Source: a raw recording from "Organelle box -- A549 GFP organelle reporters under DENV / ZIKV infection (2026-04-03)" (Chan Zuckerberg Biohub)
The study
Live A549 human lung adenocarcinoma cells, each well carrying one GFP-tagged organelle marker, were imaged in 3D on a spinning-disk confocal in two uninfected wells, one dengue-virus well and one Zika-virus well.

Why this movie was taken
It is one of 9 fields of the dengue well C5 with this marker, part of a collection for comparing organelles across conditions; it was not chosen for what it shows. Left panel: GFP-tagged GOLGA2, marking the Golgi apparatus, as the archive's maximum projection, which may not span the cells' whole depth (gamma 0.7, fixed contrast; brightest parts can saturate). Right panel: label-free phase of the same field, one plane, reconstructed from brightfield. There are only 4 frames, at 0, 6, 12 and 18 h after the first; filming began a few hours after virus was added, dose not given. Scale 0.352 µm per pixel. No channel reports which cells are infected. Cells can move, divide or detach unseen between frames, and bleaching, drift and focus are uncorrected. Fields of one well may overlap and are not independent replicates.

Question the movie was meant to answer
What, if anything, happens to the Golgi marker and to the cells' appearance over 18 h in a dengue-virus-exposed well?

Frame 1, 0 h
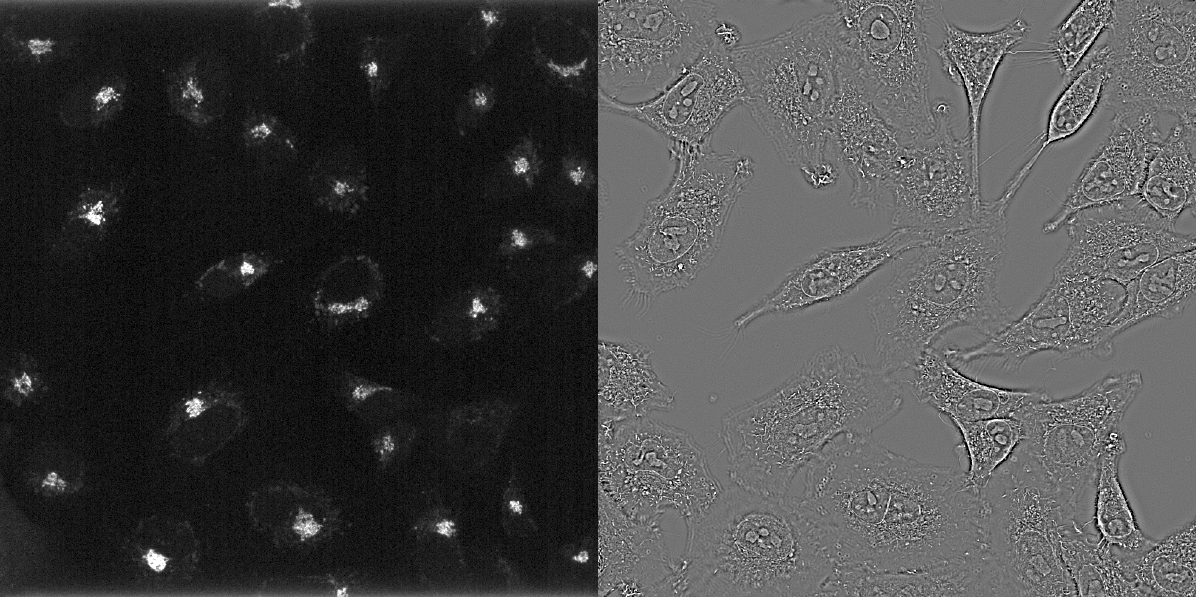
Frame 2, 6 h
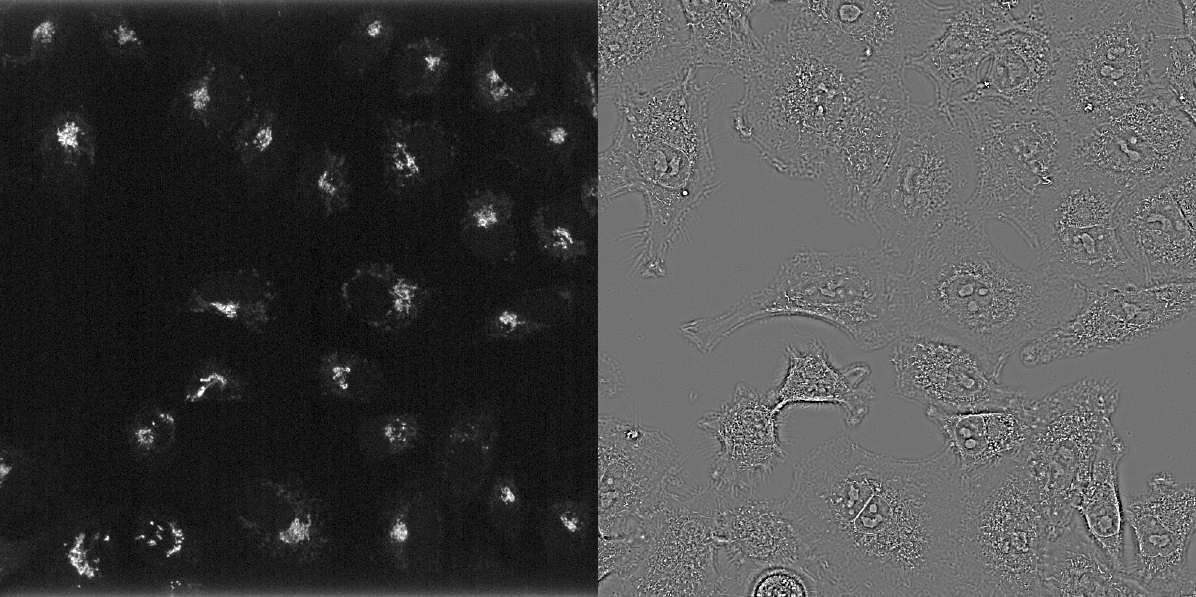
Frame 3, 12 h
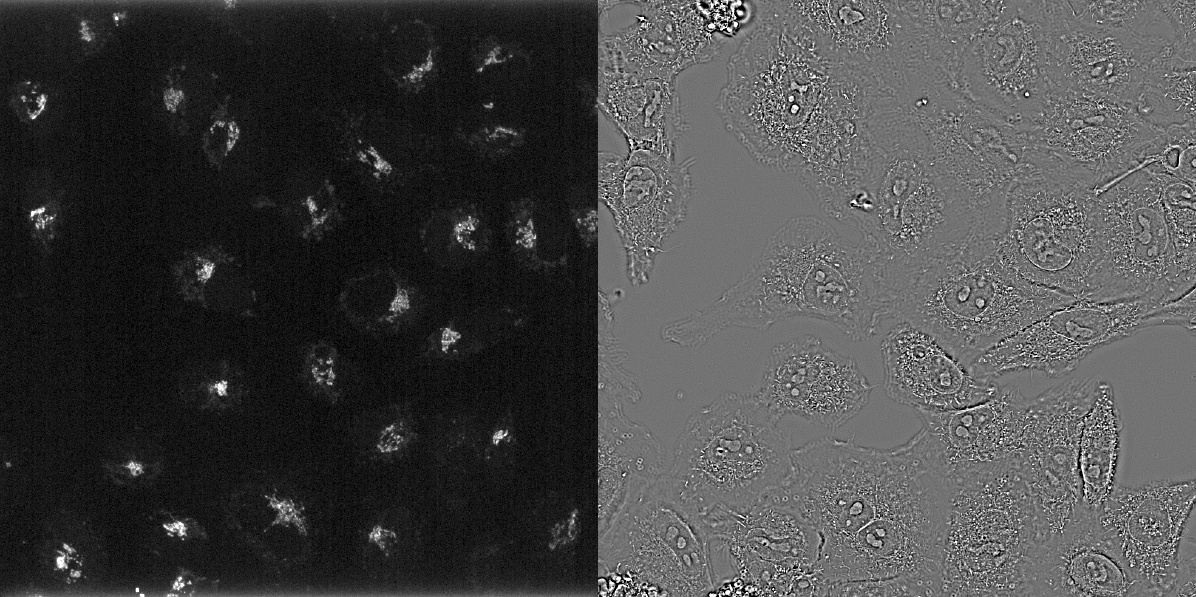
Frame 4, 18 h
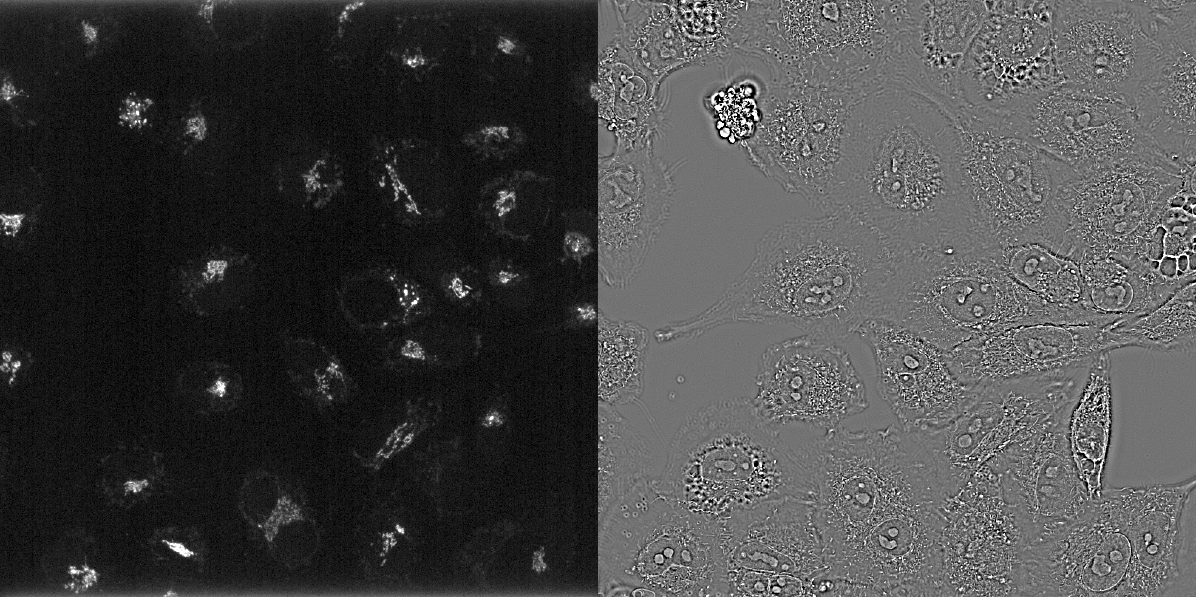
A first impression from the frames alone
Golgi ribbon opens across the field by 12 h, then partly re-tightens, without leaving the nucleus. Solid GOLGA2 clusters give way to rings, strands and gapped groups. The notes' typical radius goes 1.9, 2.4, 2.8, 2.6 µm, while uninfected fields are noted to stay near 2 µm. Staying juxtanuclear argues against loss of microtubule-based gathering, which normally scatters stacks to the periphery. Weaker links between stacks or swollen cisternae fit better. A change shared by most cells, including cells with no visible injury, could be a response to NS1, cytokines or stress rather than only to infection of each cell. Virus as the cause is inference.

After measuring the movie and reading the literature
Golgi loosens within hours in a dengue-exposed well
In two fields of one dengue-exposed well, the Golgi of many lung cells changed within 6 to 12 hours from a tight clump to a looser, gapped network near the nucleus, while most Golgi in three uninfected fields stayed compact; which cells were infected is unknown.

What cannot be tested comes first: no channel marks infected cells, there is one dengue well, and only a projection is available. Cause and mechanism are therefore inference.

What is seen is that the Golgi loosens. At the first frame dengue and uninfected Golgi cannot be told apart (2.33 against 2.17 µm, p 0.51). By 12 h many dengue-well cells show arcs, strands and gapped groups, and 36 of 43 Golgi in two fields are larger than the control median, against 31 of 63 control Golgi. The median radius in the main field goes 2.36, 2.57, 3.11, 2.69 µm; the second field goes 2.28, 2.81, 3.26, 3.04; three fields in two uninfected wells stay between 2.03 and 2.28.

The claim needs narrowing. Only 13 of 43 exceed the control 90th percentile at 12 h, so the shift is broad but moderate. One control field at 18 h has 9 of 31 above that mark, close to the main field's 7 of 22, although its median does not move. The re-tightening is not demonstrated: the median falls and solidity recovers, but p is 1.0 and 0.28, the upper tail grows, and linked Golgi do not shrink. The first 6 h step is not significant in the main field alone (p 0.11). The single Zika field is looser than controls from 6 h but shows no significant change over time.

Could image handling have made it? Blur, regrouping, removal of close neighbours and removal of high-phase-contrast cells leave it. Dimming contributes somewhat, since dim control Golgi are larger, but at matched brightness dengue Golgi remain larger, least clearly among the brightest (n 10). A maximum projection could turn a change of cell height or orientation into a change of outline; controls processed alike do not shift, but only the 3D data would settle this.

At 12 h none of 24 cropped Golgi reaches the cell edge (by eye), which argues against gross microtubule loss (established knowledge) without identifying the broken link.

The likeliest cause is dengue-associated remodelling from secretory load; a well effect is the main rival. The nearest paper opened, PMC8648732, reports GM130 expansion and dispersal at 48 h in infected Vero, BHK-21 and mosquito cells and with NS1 alone. What is left as new is an earlier, milder, near-nuclear form in live A549 cells: a new case of a known kind. Staining for NS3 cell by cell in replicate wells, with inactivated-virus and conditioned-medium controls, would decide.

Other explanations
1. Well effect (handling, inoculum additives, reporter state), about 0.2. For: one dengue well. Against: 0 h overlaps controls and two control wells agree. Untestable here.
2. Projection, display, blur or bleaching as the whole cause, about 0.05. A maximum projection can flatten a Golgi seen edge-on, or clip one leaving the slab, so a change in cell height could change the outline; the 3D data are needed. Against: all wells are processed alike and controls do not shift; blur of 2 or 3 px keeps the difference. Saturation broadens brighter Golgi, which are mostly controls, so it works against the finding. Partly for: dim control Golgi are larger (rho -0.18) and dengue Golgi dim (DENV_7 peak 0.53 to 0.25). At matched peak, 12-18 h, control vs dengue: 2.53 vs 3.26 µm (dim, n 26/43), 2.08 vs 3.02 (middle, n 69/31), 2.07 vs 2.36 (bright, n 43/10).
3. Cell spreading or density, about 0.05. Control fields fill more (up to 0.94-0.97) without a median shift. Spread area per cell was not matched.
4. Mitosis or death only, below 0.05 as the whole cause. Excluding the top fifth of local phase contrast: main 2.46/2.52/3.21/2.87, DENV_7 2.34/2.91/3.47/3.00. Dying cells do add to the tail. G2 arrest is not excluded.
5. Merged neighbouring Golgi, below 0.03. Keeping only Golgi more than 15 µm from another leaves 2.36/2.57/3.11/2.69 and 2.28/2.94/3.26/3.04; two other groupings agree.
6. Bystander response to NS1 or cytokines within the virus explanation, about 0.2: untested.

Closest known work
Nearest opened: PMC8648732 (passages read), flavivirus Golgi stress response. Same: GM130 (=GOLGA2), dengue and Zika, Golgi expansion or fragmentation; NS1 alone suffices, NS3 does not. Differs: BHK-21, Vero and C6/36 cells fixed at 48 hpi (NS1 transfection 24 h), MOI 3, diffuse monensin-like pattern through the cytoplasm. Left as new: an earlier, milder, near-nuclear loosening followed live in A549, in one well.
Not opened, search abstracts only: PMC11627363, H5 influenza swells and fragments Golgi in A549; PMC8473243, SARS-CoV-2 fragments Golgi by 6 h, complete by 12 h; PMC7925091, hepatitis C Golgi fragmentation through IRGM/NLRP3/ASC; PMC8435300, Golgi barely visible by EM in Zika-infected glioblastoma cells.

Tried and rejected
Rejected as whole causes: blur, bleaching, threshold (25% and 40% agree), grouping, merged neighbours, field coverage, abnormal cells. Re-tightening tested by population and by linked Golgi: not demonstrated. Linking can mis-pair cells at 6 h intervals; its only steps with p below 0.05 were 0-6 h in the dengue fields (n 14 and 9, p 0.035 and 0.039), the later steps not. Piece counts are uninformative (medians 1-2). Nuclear distance not measured. Not opened: ZIKV_8, DENV_6, DENV_8, uninfected1_7 (five-movie limit).

